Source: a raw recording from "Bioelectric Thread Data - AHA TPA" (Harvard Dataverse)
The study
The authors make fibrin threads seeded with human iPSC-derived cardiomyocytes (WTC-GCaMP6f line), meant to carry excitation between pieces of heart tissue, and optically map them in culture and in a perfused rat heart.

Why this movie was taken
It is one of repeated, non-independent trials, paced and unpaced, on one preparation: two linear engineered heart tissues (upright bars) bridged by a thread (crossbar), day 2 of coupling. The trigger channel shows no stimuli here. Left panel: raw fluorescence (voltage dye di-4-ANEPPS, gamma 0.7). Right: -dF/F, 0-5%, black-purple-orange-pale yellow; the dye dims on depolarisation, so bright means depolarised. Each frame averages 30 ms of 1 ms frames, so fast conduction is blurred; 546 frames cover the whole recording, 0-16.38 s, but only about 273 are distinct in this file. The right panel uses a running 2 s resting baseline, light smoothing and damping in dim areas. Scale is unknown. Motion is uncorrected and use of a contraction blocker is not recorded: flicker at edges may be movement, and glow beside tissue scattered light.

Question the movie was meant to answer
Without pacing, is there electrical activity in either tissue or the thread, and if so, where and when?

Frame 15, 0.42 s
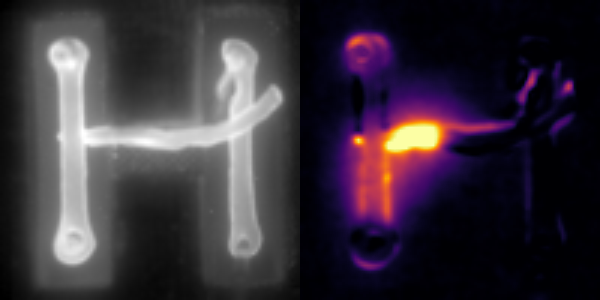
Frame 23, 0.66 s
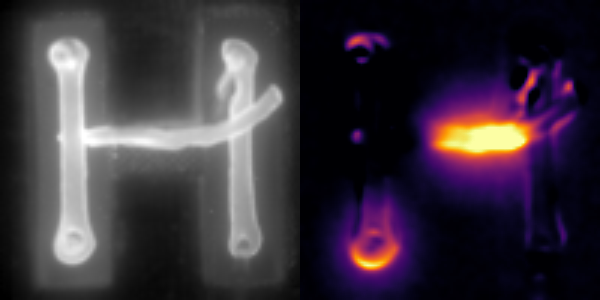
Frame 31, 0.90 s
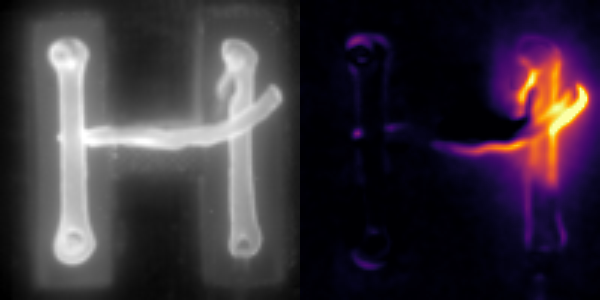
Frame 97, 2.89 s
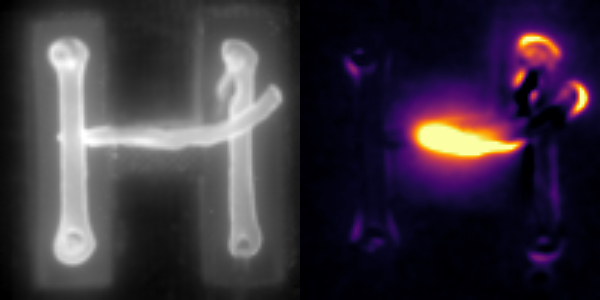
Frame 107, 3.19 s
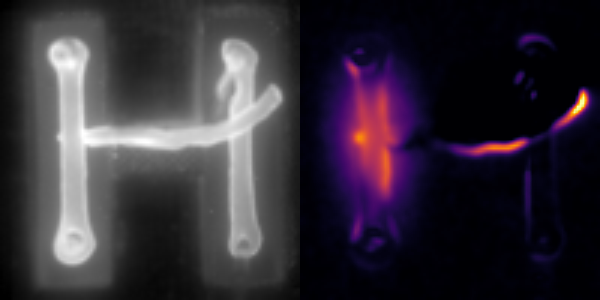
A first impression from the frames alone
The contact delays tissue-to-thread entry more than thread-to-tissue entry, opposite to simple source-sink expectation. Seen: in four upward left-tissue beats (entries near 6.1, 8.95, 11.5 and 14.6 s) the tissue beside the junction fires and climbs on without slowing, while the thread's left end follows roughly 0.1 s later. In the single reverse beat the thread excites the left shaft within about 0.05 s. Established: passage from a thin strand into a larger tissue is normally the harder direction. Inference: cells at the thread's end may be few, immature or coupled only at certain points, so the thread needs long charging, while the tissue near the contact is easily excited. The first beat, coming from above, showed a shorter delay (about 0.05 s), so the approach angle may also matter.

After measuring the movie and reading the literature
Does the contact delay one direction more?
Excitation takes about 0.1 s to enter the cell-seeded thread from the left tissue, and about 0.19 s at faster rates, but the claim that the return from thread to tissue is quicker rests here on a single beat blurred by the thread's glow, and is only hinted at by another recording of the same preparation.

The test that would settle the claim, both directions at equal rates in one recording with 1 ms frames, cannot be run from these files. The direction claim rests on one reverse beat here and on a comparison between recordings.

When a beat climbs the left tissue, the thread does not fire with the tissue beside it. In 4 of 4 upward beats the thread edge follows by 0.092-0.109 s, while the shaft wave carries on; a fit separating tissue from thread glow agrees. The delay is present in 32 of 32 tissue-to-thread beats over five movies of this one preparation. Perhaps 0.05 s of it is ordinary sideways travel (inference).

The reverse half is weak. The thread's signal is nearly three times the tissue's, and its glow covers the contact. Estimates for the single reverse beat are -0.08, 0.02, 0.06 and 0.16 s. A measure less open to glow, transit between the thread and shaft 15 rows away, gives 0.21 s in reverse, against 0.24-0.27 s for upward and 0.17 s for downward forward beats. So this movie does not show an asymmetry.

The reader's approach-angle idea is also not established. Descending beats in 034 have shorter delays (0.073-0.082 s), but in the two checked the thread-side edge of the tissue fires first, which would account for most of the difference.

The sister movies add a clearer result: the entry delay depends on rate. In 034 it goes from 0.092-0.100 s (2 beats, 2.7-3.2 s cycles) to 0.188-0.194 s (2 beats, about 1.05 s); at 1 Hz (042) it is 0.187-0.195 s in 8 of 8 beats. A tilted wave in the tissue contributes some of this in several beats, but not in one of the two in 034.

In 057, with the other tissue paced, the thread drives this tissue and a dropped thread beat is matched by a tissue pause. Reverse transit is 0.22-0.24 s in one beat at 1.13 s and 0.30-0.33 s at 0.67 s, both below the 0.337-0.385 s of forward beats at 1.0-1.22 s. This favours the reader's direction, but the mould was rotated, the pacing site moved, and one reverse beat matches in rate.

Frame averaging could not produce a 0.1 s lag; scattered light could produce the short reverse time. The thread is also nearly as wide as the tissue, so the thin-strand expectation is only loosely relevant. Purkinje junctions are modelled with the opposite sign; rate-dependent junction delay is known from the AV node. The dataset record mentions neither. The cellular cause is untested.

Verdict: a real, rate-dependent entry delay at one contact; direction asymmetry possible (about 25%), not established.

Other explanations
1. True direction asymmetry, entry to thread slower than exit (about 25%). For: forward-up transit is 0.337-0.385 s at cycles of 1.0-1.22 s (10 beats with known cycle; 032, 034, 042), reverse 0.221-0.237 s in one 1.13 s beat and 0.295-0.329 s at 0.67 s (057). Against: separate recordings, mould rotated, paced site moved, 1 matched reverse beat, no descending forward beats at short cycles; 5 of 5 long-cycle descending forward transits (0.166-0.189 s) are shorter than the single long-cycle reverse transit (0.21 s), although these start near the measured row and run ahead on the thread side.

2. Thread glow advances the apparent reverse time (about 80% as the reason for the reader's 0.05 s; compatible with either view). For: thread signal about 7% against 2.5% for tissue; nearer strip reads earlier; 30% extrapolation turns negative. Against: half-maximum extrapolation from rows 8-22 px away also gives a short value, and sideways travel across the shaft would give the same strip order.

3. Geometry or a tilted wave (about 40% as a contributor). For: which shaft edge leads varies between beats, and the lowest forward value, 0.061 s (032, 9.24 s), occurs when the thread-side edge leads by about 0.07 s. Against: the upward beats of the main movie show little tilt (0-0.01 s at row +9) and still have the delay.

4. Frame averaging or compression (below 5% for the forward delay): 30 ms bins cannot make a 0.1 s lag, and 20 ms movies show it.

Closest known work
Nearest opened: PMC12089142 (passages), Purkinje-myocardial junctions. Its model sets retrograde passage (muscle to thin fibre) easier, about 1-3 ms, than anterograde, 5-8 ms, citing Tan 1989. Same: direction-dependent delay at a strand/tissue contact. Differs: opposite sign to the reader's claim, native junctions, milliseconds. 

PMC10154624 (passages): di-4-ANEPPS mapping; Purkinje-ventricular delays 3.4-7.8 ms; atrium-to-AV-node delay above 40 ms that grows with fast pacing. Same: rate-dependent junction delay. Differs: native rabbit tissue. What is left as new after these: a rate-dependent entry delay of 0.1-0.2 s at one engineered thread-tissue contact.

PMC4217357 (passages): review; a small strand meeting a large tissue is prone to block; sudden change in fibre direction can delay or block. Same principle, no engineered bridge.

PMC6864514 (passages): pacemaker spheroids driving a myocyte monolayer; less coupling helps the source. No reciprocal delays.

PMC12477673 (search result opening only): intermittent coupling of small engineered heart tissues to rabbit myocardium.

PMC7733572 (search result opening only): rate-dependent unidirectional pulmonary vein-atrium conduction in one patient.

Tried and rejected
Display-panel values for the thread: clipped at 5%. Uncorrected half-maximum at junction rows: glow. Limb extrapolation for the main reverse beat: unstable, 0.022 s at half-maximum and -0.079 s at 30%. Glow unmixing: good on synthetic traces, poor fit to the real reverse beat, kept only as one bound. The 30% results for 034, 037, 042 and 057 and the strip maps for 057 were cut off by the output limit and not seen, so threshold dependence and tilt are unchecked there. First attempt on 042 failed, redone. No exact duplicate frames or odd-even alternation found, so the stated halving of distinct frames was not visible. The right-hand thread crossing was timed but not used: oblique overlap and ambiguous beat pairing at 0.67 s; the reader's comparison with it is therefore untested. 035 and 036 not opened (limit of five).

